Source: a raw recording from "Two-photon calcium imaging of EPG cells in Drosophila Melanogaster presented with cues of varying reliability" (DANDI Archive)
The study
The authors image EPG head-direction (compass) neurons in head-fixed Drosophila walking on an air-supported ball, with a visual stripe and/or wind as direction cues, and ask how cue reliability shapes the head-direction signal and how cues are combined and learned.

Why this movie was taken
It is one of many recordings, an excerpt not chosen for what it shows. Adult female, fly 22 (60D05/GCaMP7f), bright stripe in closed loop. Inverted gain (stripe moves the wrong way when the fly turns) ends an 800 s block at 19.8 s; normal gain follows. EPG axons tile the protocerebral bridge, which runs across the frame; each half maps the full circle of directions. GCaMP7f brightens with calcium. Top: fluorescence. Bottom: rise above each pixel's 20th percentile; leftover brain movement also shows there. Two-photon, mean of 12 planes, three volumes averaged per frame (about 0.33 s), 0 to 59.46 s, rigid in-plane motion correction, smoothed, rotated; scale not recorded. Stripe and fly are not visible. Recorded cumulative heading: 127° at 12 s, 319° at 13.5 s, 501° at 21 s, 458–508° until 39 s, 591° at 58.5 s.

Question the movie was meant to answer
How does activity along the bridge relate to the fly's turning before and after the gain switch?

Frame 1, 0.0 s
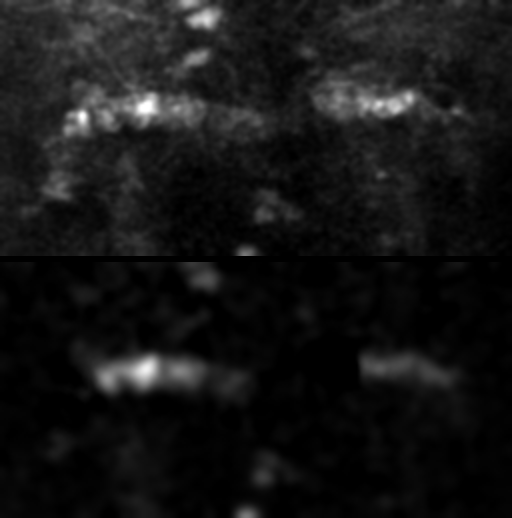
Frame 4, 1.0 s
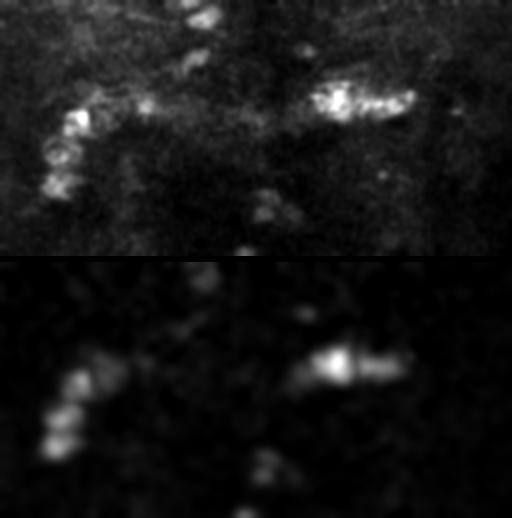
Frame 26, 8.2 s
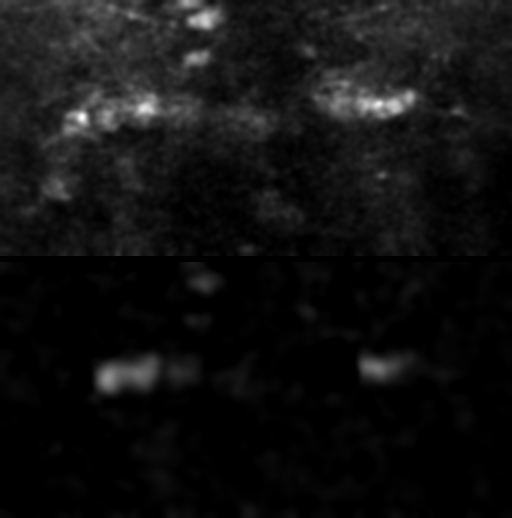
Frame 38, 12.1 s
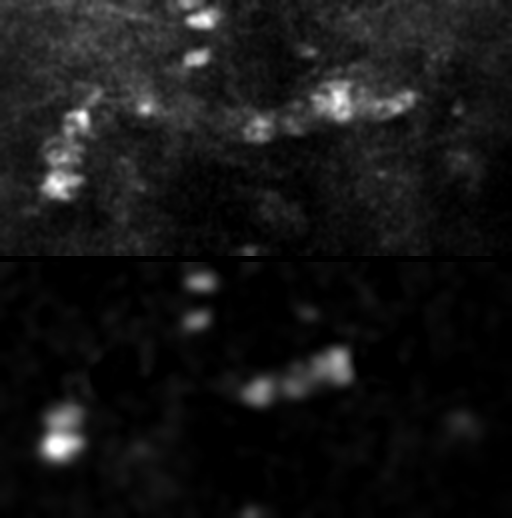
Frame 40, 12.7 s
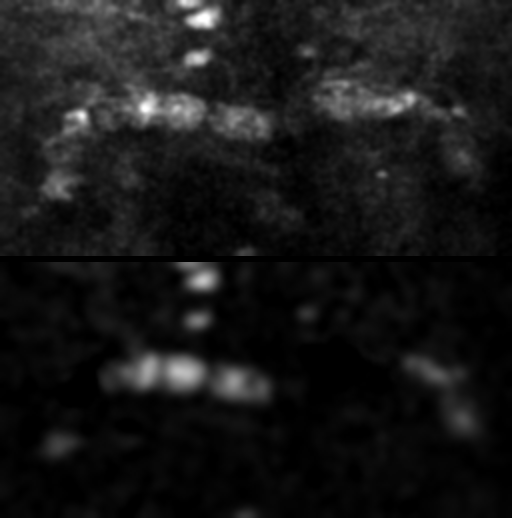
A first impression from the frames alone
The slip near 6 s returns the bump close to where it started at 0 s: an excursion and correction lasting several seconds. The pattern at 8.2 s (mid-bridge axons in one half, middle to outer axons in the other) closely resembles that at 0.0 s. The unexplained forward swing of about 135° in the first second and the backward change of about 130° near 6 s therefore nearly cancel, while heading changes little. The notes treat the second change as a loss of register; it could instead restore the bump's earlier relation to heading after about five seconds at a displaced position. That resembles the 48.7 to 52.3 s event under normal gain, so long-lived displaced states may not be specific to inverted gain. Grouping the two events is inference.

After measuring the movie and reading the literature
Fly compass signal slips, then returns
In one fly whose visual world turned the wrong way, the compass signal spent about five seconds pointing elsewhere and then went back near its usual relation to the fly's heading, but this is one event, its starting point was a single frame caught mid-movement, and its cause is untested.

What could not be tested comes first: the fly's heading is given only every 1.5 s, the stripe's position is not recorded here, and nothing before 0 s is available. The cause of the events is therefore untested.

Compass neurons hold a bump of activity whose position, plus an offset, gives the fly's heading. The first reader saw that at 8.2 s the bump lay roughly where it had been at 0 s, after about five seconds elsewhere, and proposed a correction rather than a loss of register.

In this one event in one fly the displacement and landing are real. After correcting for heading, the offset averaged +83° from 1 to 5.6 s and -126° from 6 to 9.5 s, while recorded heading stayed within 75°. The regained offset lies 23° from the one held through the following 40 s of normal gain, -103°, which is better evidence for recovery than the resemblance to frame 1. But a landing this close has a 13% chance, and of three abrupt jumps found in six movies only this one landed within 35° of the fly's normal-gain offset.

Other measurements also count against the account. The starting position is one frame, when the bump moves fastest, about 200°/s; it may be the tail of an earlier turn. Offsets 8.2 s apart agree as well in 27-49% of pairs in every movie. All three abrupt jumps occur when the bump is at its dimmest, so noise may set where it reappears. Averaging three volumes per frame, with slow calcium decay, could also make a fast sweep look like a fade and reappearance, though it could not make plateaus lasting seconds.

Are displaced states special to inverted gain? Time far from the normal-gain offset was greater under inverted gain in 6 of 6 flies, but that reference is biased; with each block's own mean it is 5 of 6, reversed in fly 18. In two flies it is largely stripe-following. Abrupt jumps do not differ, two in 159 s inverted and one in 199 s normal. So the reader's suggestion is neither shown nor excluded. The 48.7 s event ends with a recorded turn and should not be grouped with this one.

Competition between heading and the old stripe mapping is my inference; at 6 s their predictions nearly coincide. The nearest paper, PMC12321575, describes unpredictable dynamics early in inverted gain and heading- or stripe-tracking by block; the passages read do not describe such returns. Returns to a stored orientation are known in mice and stored offsets in flies.

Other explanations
1. The first-second swing is the tail of a turn begun before the clip, so no excursion from a resting state was seen to begin (about 35%). For: speed decays from frame 1; similar speeds occur in the recorded 12-13.5 s turn. Against: only 27° was recorded by 1.5 s, so lag alone would have to supply over 100°. Not testable without earlier frames.

2. Wander that happened to land near the usual offset (about 25-30%). For: 27-49% of pairs 8.2 s apart agree within 35°; 13% chance landing; only 1 of 3 jumps lands this close. Against: the offset then holds for about 3.5 s.

3. Stripe-driven snap under the old mapping (about 20%). For: 6-9.5 s is a median 36° from the stripe prediction, against 18° from the heading prediction, so the two are not separable at this heading. Against: in the stripe frame, frame 1 and 8.2 s differ by about 90°, so this would not be a return.

4. Weak signal as the fly stops (shown for the jump itself; under 10% for the plateau). All 3 abrupt jumps fall at the 0-1st amplitude percentile, so noise while the bump is weak may set where it reappears. The location strengthens by 8-9.5 s, coherence 0.49-0.60 at 8.2-8.5 s.

5. Displaced states not specific to inverted gain (the reader's suggestion). Evidence is mixed. Time more than 90° from the normal-gain offset was greater under inverted gain in 6 of 6 flies (62/7, 28/1, 44/0, 10/0, 66/0, 92/19%), but that reference favours normal gain. With each block's own mean it is 5 of 6 (18/7, 11/1, 28/0, 10/0, 30/0, and reversed in fly 18, 0/19). In flies 17 and 24 it is largely stripe-following (stripe R 0.65 and 0.82). Abrupt jumps do not differ: 2 in 159 s inverted, 1 in 199 s normal, which favours the reader.

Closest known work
Nearest: PMC12321575 (opened), same recordings and same conflict; it treats heading-tracking and stripe-tracking as outcomes of a block. Left as new: one seconds-long displacement and return within the late inverted block of one fly, with the 6 s jump at minimal bump amplitude.

PMC10060160 (opened in passages): mouse head-direction population returns to its baseline orientation after brief exposure to a rotated cue; population gain covaries with reset speed. Same: return to a stored orientation. Differs: mouse, imposed cue shifts, minutes.

PMC12724720 (opened in passages): fly bump-cue offset is stored through 6 min of darkness and usually recovered; phase deviations at low amplitude are attributed to noise. Differs: no gain inversion. That noise account also applies to the jumps here.

PMC5440168 (opened in passages): drift and larger low-frequency shifts between bump and heading in darkness. Differs: no conflict.

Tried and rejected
- Frame 1 as a stable starting state: speed is maximal there.
- Calcium lag as the cause of the return: assumed lags of 0-0.8 s change the offset difference by 1°.
- Pure heading-tracking or pure stripe-tracking in the inverted segment: R 0.44 and 0.46.
- Grouping with 48.7-52.3 s: that event ends with a recorded turn.
- Jumps as specific to inverted gain: 2 against 1.
- Display and processing: three volumes per 0.33 s frame, 12-plane mean and GCaMP decay could make a fast sweep look like a fade with both sites dim together at 5.9-6.2 s, so fade and sweep are not firmly separable. They could not create the displaced plateau or the new one, which last seconds. The clip's arbitrary start could create the apparent starting position. Heading given every 1.5 s could hide turns between samples. The bottom panel's percentile baseline was not used for phase; the top panel was.
- Searches found no report of this pattern; word-matched, so absence is weak evidence.

